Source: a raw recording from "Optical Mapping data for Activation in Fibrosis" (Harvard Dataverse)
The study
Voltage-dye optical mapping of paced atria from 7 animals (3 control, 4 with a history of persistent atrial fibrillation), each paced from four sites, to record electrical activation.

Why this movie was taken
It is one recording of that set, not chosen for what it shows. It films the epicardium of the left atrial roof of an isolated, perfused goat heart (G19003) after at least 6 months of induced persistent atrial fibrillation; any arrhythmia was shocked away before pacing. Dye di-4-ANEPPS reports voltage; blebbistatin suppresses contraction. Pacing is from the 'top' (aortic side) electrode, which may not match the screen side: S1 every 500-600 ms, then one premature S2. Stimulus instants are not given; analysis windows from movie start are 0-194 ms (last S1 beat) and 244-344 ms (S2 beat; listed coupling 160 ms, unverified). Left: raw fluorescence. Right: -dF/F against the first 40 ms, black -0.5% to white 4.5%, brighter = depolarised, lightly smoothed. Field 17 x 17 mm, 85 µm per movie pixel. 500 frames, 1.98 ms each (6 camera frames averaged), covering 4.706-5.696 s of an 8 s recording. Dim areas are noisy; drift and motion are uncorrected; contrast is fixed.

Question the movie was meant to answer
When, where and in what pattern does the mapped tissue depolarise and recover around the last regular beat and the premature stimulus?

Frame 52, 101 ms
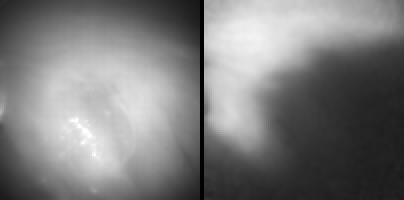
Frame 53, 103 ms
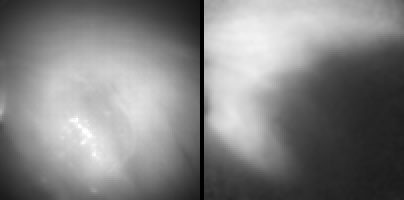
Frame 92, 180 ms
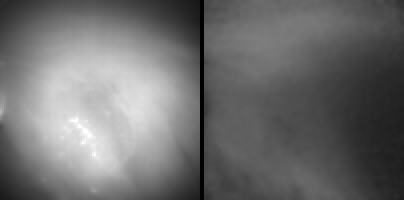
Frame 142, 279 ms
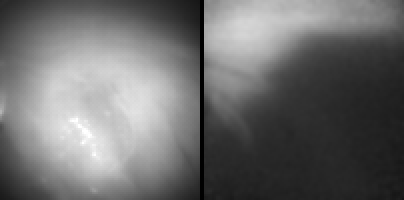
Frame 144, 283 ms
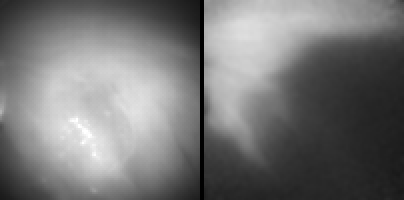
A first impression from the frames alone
One patch of muscle alternates strong-weak over six beats while the neighbouring finger hardly does. Seen: the notch peaks near 2.1, 1.25, 1.5, 1.0, 1.6 and 1.15%, and the strongly depolarised edge advances and retreats by about 1-3 mm in step. It answers the third beat better than S2 despite a shorter interval. The alternation continues although the entry route changes, which weakens wave angle as the only cause. Inference: some of the muscle, perhaps one layer, fires every second beat (2:1 block). Strength alternans is also possible. A patch that conducts on alternate beats could act as a barrier that moves from beat to beat.

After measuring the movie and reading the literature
Strip of atrial muscle fires every other beat
In one recording of a goat atrium with a history of fibrillation, a strip of muscle beside a fast-conducting bundle gave a delayed response of its own on 3 of 6 beats (1, 3 and 5) and little or none on beats 2, 4 and 6, although the bundle fired on all six.

What could not be tested comes first: nobody recorded from the silent muscle itself, only 1 s of an 8 s recording is here, and the result is not securely repeated in another animal. The claim is for one movie and six beats.

After the last regular beat and the premature beat, four more beats follow about 150-165 ms apart. A fast oblique finger of muscle fires on 6 of 6. A 22 mm2 band beside it goes strong, weak, strong, weak, strong, weak: 2.23, 1.43, 1.57, 1.16, 1.76, 1.32%. In 53 of 53 band rows every strong beat exceeds every weak beat relative to its neighbour.

Does part of the band truly fail on alternate beats? Over y 50-88, the strong-beat upstroke lags the finger by more than any weak beat does in 39 of 39 rows. Subtracting the scaled neighbour leaves an action-potential-shaped signal on 3 of 3 strong beats and close to nothing on beats 2 and 4, whichever weak beat sets the scale. Against this, the upper band shows the lag difference in only 4 of 14 rows, beat 6 keeps a residual of 0.06-0.10%, and beats 3 and 5 reach only half to two thirds of beat 1. Local 2:1 activation is therefore likely, not proven; graded amplitude alternans remains the main rival.

Wave direction is a poor explanation: beats 5 and 6 enter the finger almost identically (r 0.94, 41 and 39 degrees) but respond differently. Nor does the preceding interval sort the beats: failure follows the longest, 182 ms, and response follows 154 ms. Time since the last response would sort them, but that is inference, as is slow recovery of excitability. The first reader's "layer" and moving barrier are untested.

Could processing make it? The display is smoothed by one camera pixel (0.17 mm) and 1.4 ms and six frames are averaged to 1.98 ms; the band moves by 0.8-2.5 mm and both steps treat all beats alike. They could blur lags, not alternate them. Local-baseline raw values show the same pattern, and a shift would not brighten both flanks. The excerpt does limit the count: six values alternate strictly by chance 17% of the time, and persistence is unknown.

G19004 has a region responding on alternate beats, but over four beats with changing wave direction. The fast control shows no clear case, and three movies have too few beats.

The nearest opened paper found optical amplitude alternans with intramural 2:1 block in ischaemic rabbit ventricle. What is new is the setting: an AF-remodelled atrium, unpaced rhythm, both flanks of one bundle. A new case of a known kind.

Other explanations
1. Graded amplitude or calcium-driven alternans without propagation failure: about 0.2. For: partial beats 3 and 5, beat 6 residual, no lag change in the upper band. Against: lag and shoulder vanish on weak beats over y 50-88, and the finger does not alternate.
2. Wave direction alone: about 0.03 here. Beats 5 and 6 match in entry but differ in response; directions fitted next to the band (24, 62, 4, 37, 49, 21 degrees) do not sort strong from weak. Entry of beat 4 does differ from 5 and 6 (r 0.85, 0.90), so it is not a clean comparison. Not excluded in G19004.
3. Motion, drift, baseline, display: <0.02. Raw local-baseline values agree; both flanks brighten together; shifts do not alternate.
4. Restitution from the preceding interval alone: <0.05.
5. Chance order: six values in random order alternate strictly 122/720 = 17% of the time (arithmetic). Period two is weakly established; the presence or absence of the delayed response is not.

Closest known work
Nearest, passages opened: PMC4357036, rabbit ventricle in acute regional ischaemia; optical amplitude alternans coincided with intramural 2:1 block on microelectrodes while surface potentials stayed normal. Same: optical amplitude alternates because some tissue fires every second beat. Different: ventricle, ischaemia, steady pacing, depth proven. Left as new: atrium after chronic AF, unpaced rhythm after S2, two flanks of one bundle in step, nearly identical entry on a strong and a weak beat.
PMC8496790 (opened): source paper; slow areas grow with S2; no beat-to-beat analysis.
PMC7047215 (passages opened): model of epicardial fibrosis and layer dissociation in AF; a possible substrate, no alternate-beat patch in the passages read.
PMC9959422 (passages opened): review of atrial alternans and block before AF; action-potential duration, not a mapped on/off patch.
PMC3630331 (abstract only): alternans in canine right ventricle, epicardial and endocardial mapping.
PMC13098657 (abstract only): epicardial-endocardial asynchrony and block in human left atrial posterior wall.

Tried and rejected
Artefact checks (registration, raw local baseline, saturation, gradient): nothing alternates. Immediate-interval restitution: rejected. Entry direction: rejected for beats 5 versus 6. Scale fitted on each weak beat in turn: result stable. Optical blur as sole source of the weak-beat signal: not accepted, because the profile decays over about 3.9 mm, longer than I would expect from scatter (inference); always-active muscle thinning with depth or fat may contribute. Anti-phase patch at the border strip: weak, and confounded by its short interval before beat 3 (150 ms; 148 at its left end). Repeat in G19004: not accepted as secure, since direction changes.

